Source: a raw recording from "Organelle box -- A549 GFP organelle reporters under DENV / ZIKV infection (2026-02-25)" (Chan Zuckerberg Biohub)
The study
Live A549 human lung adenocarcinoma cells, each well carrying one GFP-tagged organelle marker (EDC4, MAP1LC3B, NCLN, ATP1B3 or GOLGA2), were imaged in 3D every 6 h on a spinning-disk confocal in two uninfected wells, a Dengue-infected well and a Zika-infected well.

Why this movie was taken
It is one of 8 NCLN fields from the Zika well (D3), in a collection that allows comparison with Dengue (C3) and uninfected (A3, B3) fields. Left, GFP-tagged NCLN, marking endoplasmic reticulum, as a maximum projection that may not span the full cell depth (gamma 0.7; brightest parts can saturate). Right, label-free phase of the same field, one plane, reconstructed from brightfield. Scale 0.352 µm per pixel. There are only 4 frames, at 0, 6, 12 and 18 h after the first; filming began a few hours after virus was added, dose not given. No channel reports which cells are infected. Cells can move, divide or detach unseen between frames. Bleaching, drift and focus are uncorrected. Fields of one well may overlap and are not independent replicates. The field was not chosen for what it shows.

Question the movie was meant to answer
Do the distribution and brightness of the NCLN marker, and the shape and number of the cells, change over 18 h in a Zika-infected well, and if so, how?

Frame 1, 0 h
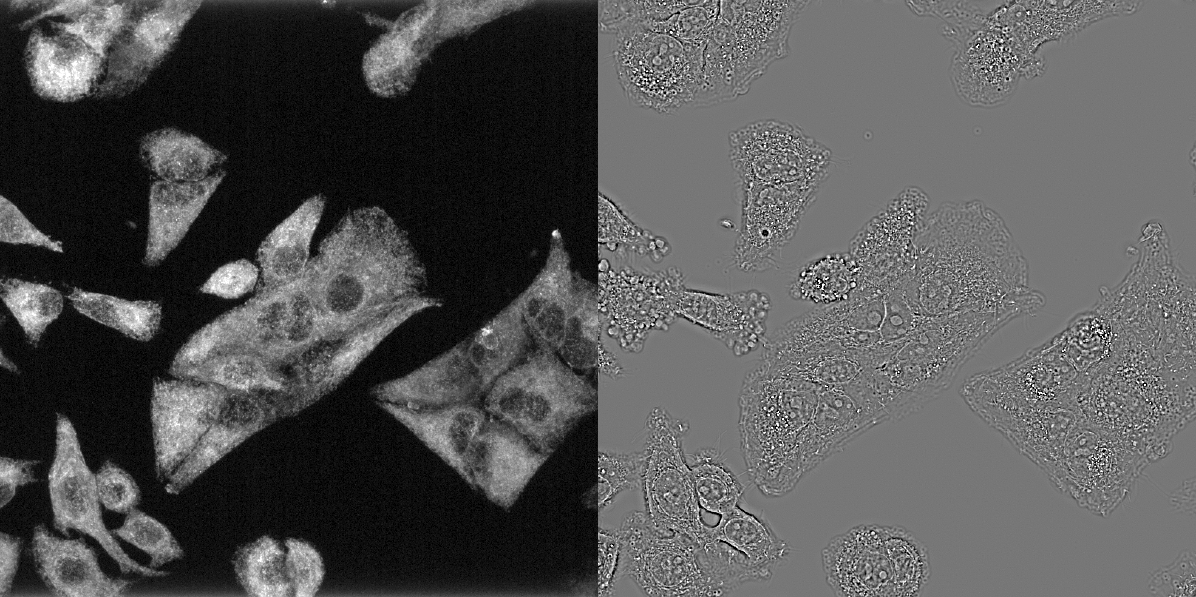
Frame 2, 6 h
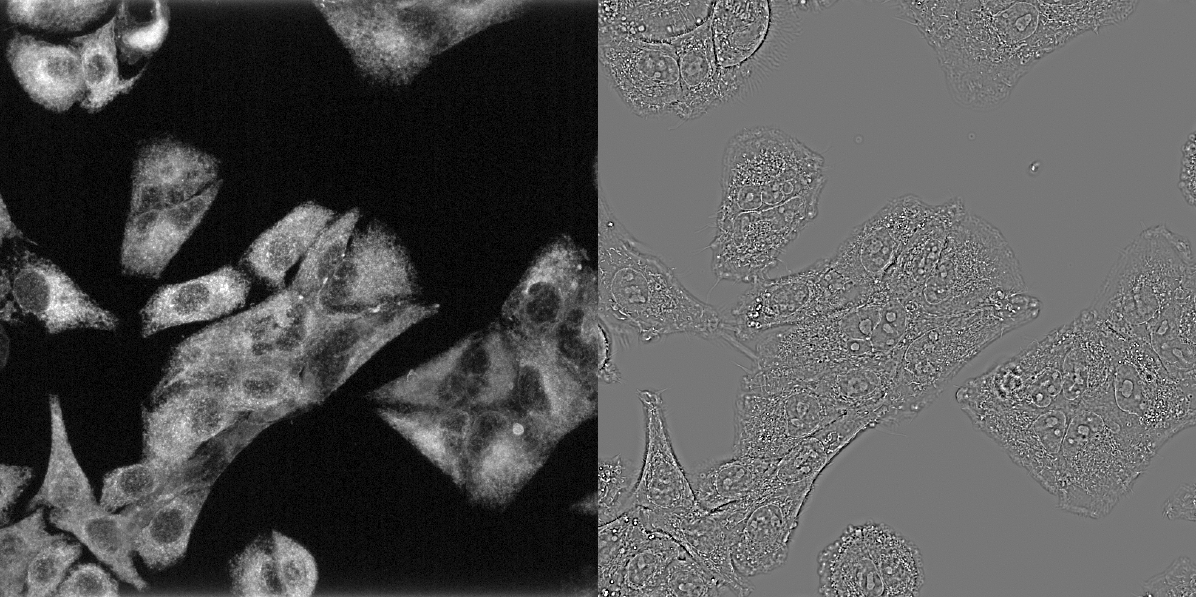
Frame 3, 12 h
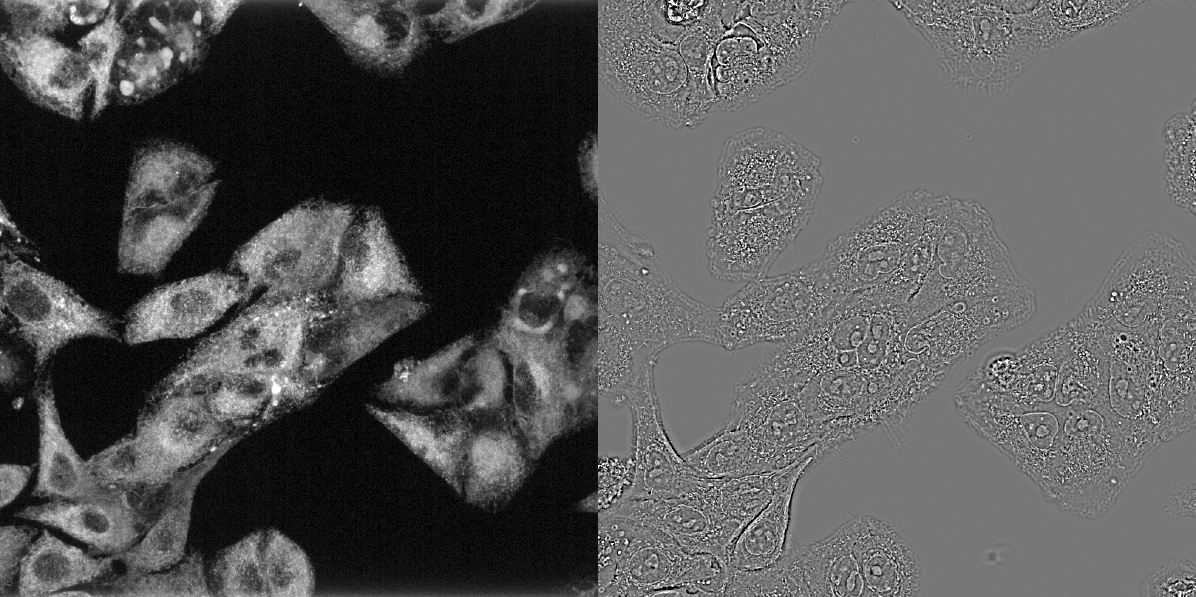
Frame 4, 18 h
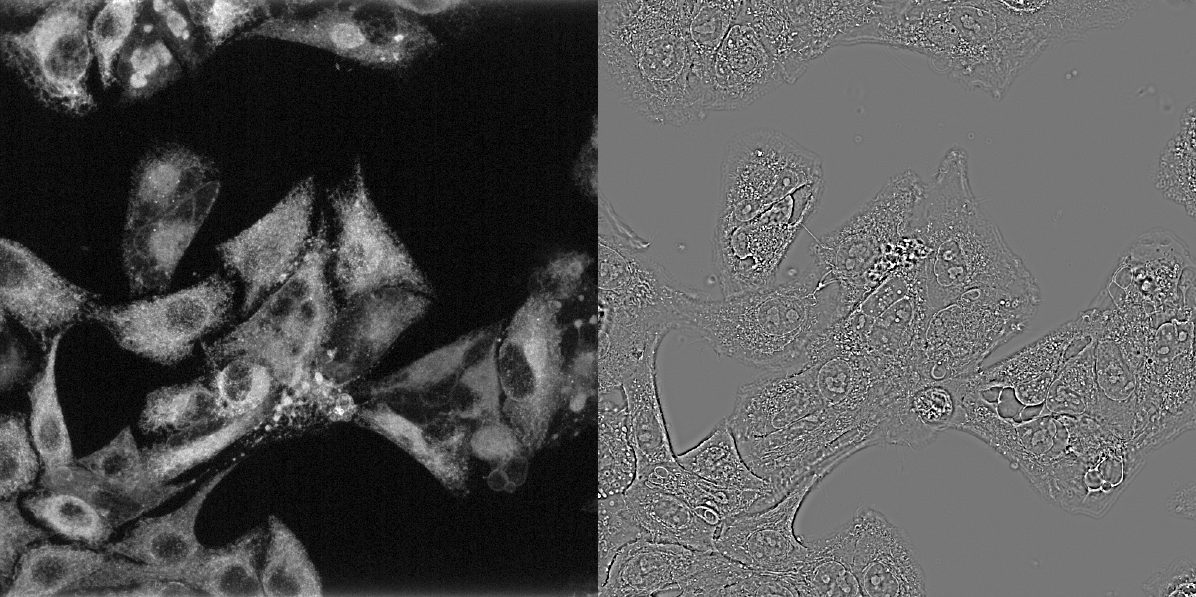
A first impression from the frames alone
ER draws into one smooth mass per cell, in step in both cells, while both stay spread. NCLN begins gathering at 6 h. By 18 h each cell holds one smooth, compact mass and its margin keeps only a sparse network of strands, although phase shows the margin still spread, so cell rounding does not explain the change. The two neighbours change together, which is unexpected if each was infected independently. They could be sisters that inherited one infection, have been infected at the same time, or share a stress. Zika is known to gather ER into perinuclear masses in other cells, but which cells are infected is not reported here.

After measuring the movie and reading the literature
Zika-well cell pair gathers ER beside nuclei
In two neighbouring cells of a Zika-treated well, the endoplasmic reticulum marker thins out at the edges and leaves one smooth clump beside the nuclei within 18 hours, which looks like the replication compartment already described for Zika and dengue, although infection of these cells was not tested.

Two tests that the cause needs could not be run: a viral stain of these cells, and the 3D stack. Infection of the pair is therefore inferred.

What is seen: in 2 of 2 cells NCLN is fairly even at 0 h, and by 18 h each holds one smooth mass beside its nuclei with only sparse strands around it. Phase shows the cells still spread: the footprint is about 2100 µm2 at 6, 12 and 18 h while the regions above 60% of mass brightness shrink to 133 and 168 µm2 and their texture becomes finer. Rounding and saturation do not explain this. A maximum projection could turn a taller cell body into a bright patch, and could miss ER outside its depth; the constant footprint and displaced nuclei argue against the first but do not exclude it. The films are not averaged over time.

Two details change the reading. The mass does not brighten; the margin dims from 0.226 to 0.110, and the pair loses 33% of its mean NCLN between 12 and 18 h against about 9% in uninfected fields. Conservation of ER is not shown. Each cell also looks binucleate, as do some uninfected cells, so I do not ascribe that to virus.

To test specificity I scored 56 automatically found bright blobs at 18 h with labels hidden, having already seen the fields. Distinct smooth masses: 18 of 46 in four infected fields, 0 of 10 in two uninfected fields, plus one uninfected 'maybe'. Against this, machine criteria did not separate the groups cleanly, and each virus has one well.

The best explanation, about 80%, is the flavivirus main replication compartment. Live imaging of Zika in HeLa cells shows sparse ER and clusters converging into a perinuclear mass of 50-300 µm2, rich in dsRNA and viral proteins; dengue does likewise. U87 cells show a dense central ER matrix overlapping dsRNA. A live dengue study reports rising perinuclear signal, unlike the late fall here.

Synchrony is real only at 6 h resolution. Two other pairs by eye also change together, in ZIKV_7 and DENV_2, but they were chosen for it. One inoculation sampled every 6 h is enough, so it is not unexpected. No paper from this experiment was found.

Deciding tests: dsRNA and NS3 staining; NCLN totals from 3D stacks; denser sampling of known sisters against unrelated neighbours. As it stands this is a clear A549 example of a known effect.

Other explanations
1. Taller cell body seen in projection: about 7%. Footprint is constant from 6 to 18 h, nuclei move apart and strands persist. The 3D stack would decide and was not available.
2. ER stress or dying cells without virus: about 9%. NCLN falls 33% and dark-edged vacuole-like borders appear in the lower cell at 18 h. Against it, 0 of 10 uninfected blobs had such a mass. Late toxicity may coexist with infection.
3. Bleaching, focus or display: about 4%. Uninfected fields dim about 9% over the last step, but uniform dimming cannot make a mass and an emptied margin while neighbours in the same frame stay grainy.

For the synchrony alone: common inoculation with 6 h sampling about 60%; sisters or clonal neighbours sharing infection or competence about 30% (mirror symmetry, both look binucleate, but no division filmed); direct spread or cytoplasmic continuity about 10%. The test that would separate them, known sisters against random pairs at finer intervals, cannot be run.

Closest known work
Nearest: PMC10754076 (opened). ZIKV in HeLa with an ER reporter: network becomes sparser, ER clusters grow, merge and converge into perinuclear main replication compartments of 50-300 µm2 holding 50.9% of cell ER versus 26.7% in control regions, rising from 16 hpi, with NS proteins and dsRNA; also DENV. Same: live time course, final single mass, sparse periphery, size. Differs: HeLa not A549, other ER reporter, infection confirmed by staining; pair synchrony did not appear in the parts read. What is left as new: only the marker and cell line, plus an untested pair timing and late NCLN loss.
PMC7708840 (passages): dense central-ER tubular matrix overlapping dsRNA in ZIKV-infected U87 cells; not a pair time course.
PMC9640912 (passages): live DENV in U2OS, perinuclear ER signal rises over 20 h; here NCLN falls late.
PMC11915877 (abstract only): JEV NS1 concentrates ER perinuclearly.
PMC5671993 (abstract only): HSV-1 gene-expression onset can vary by more than 3 h between cells under a common protocol.

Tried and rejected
Smooth-blob detector: flagged 10-30 objects per frame in all wells; not specific. Ring-contrast detector: caught the pair's masses at some times but also uninfected perinuclear ER (1-5 per frame above contrast 2). Adding a texture cut (contrast >2, texture <0.08) gave at 12/18 h: Z8 4/6, Z7 3/5, Z1 2/3, D2 8/6, U2_8 0/1, U1_7 0/1; so uninfected is not zero by machine, and the cut was chosen after seeing the data. Sliding windows, share with concentrated NCLN: rises in this field 0.039 to 0.394, but uninfected fields also reach 0.125 and 0.227 at 18 h. Isolated groups: pair 0.386 to 0.450, uninfected 0.315-0.398, not time-matched at 18 h; the DENV dim-pair box at 6 h may include debris and is ignored. Searches for sister-cell synchrony, binucleation in Zika infection and NCLN in flavivirus infection found nothing directly matching. Virus-caused binucleation dropped: cells that look binucleate occur in uninfected fields.

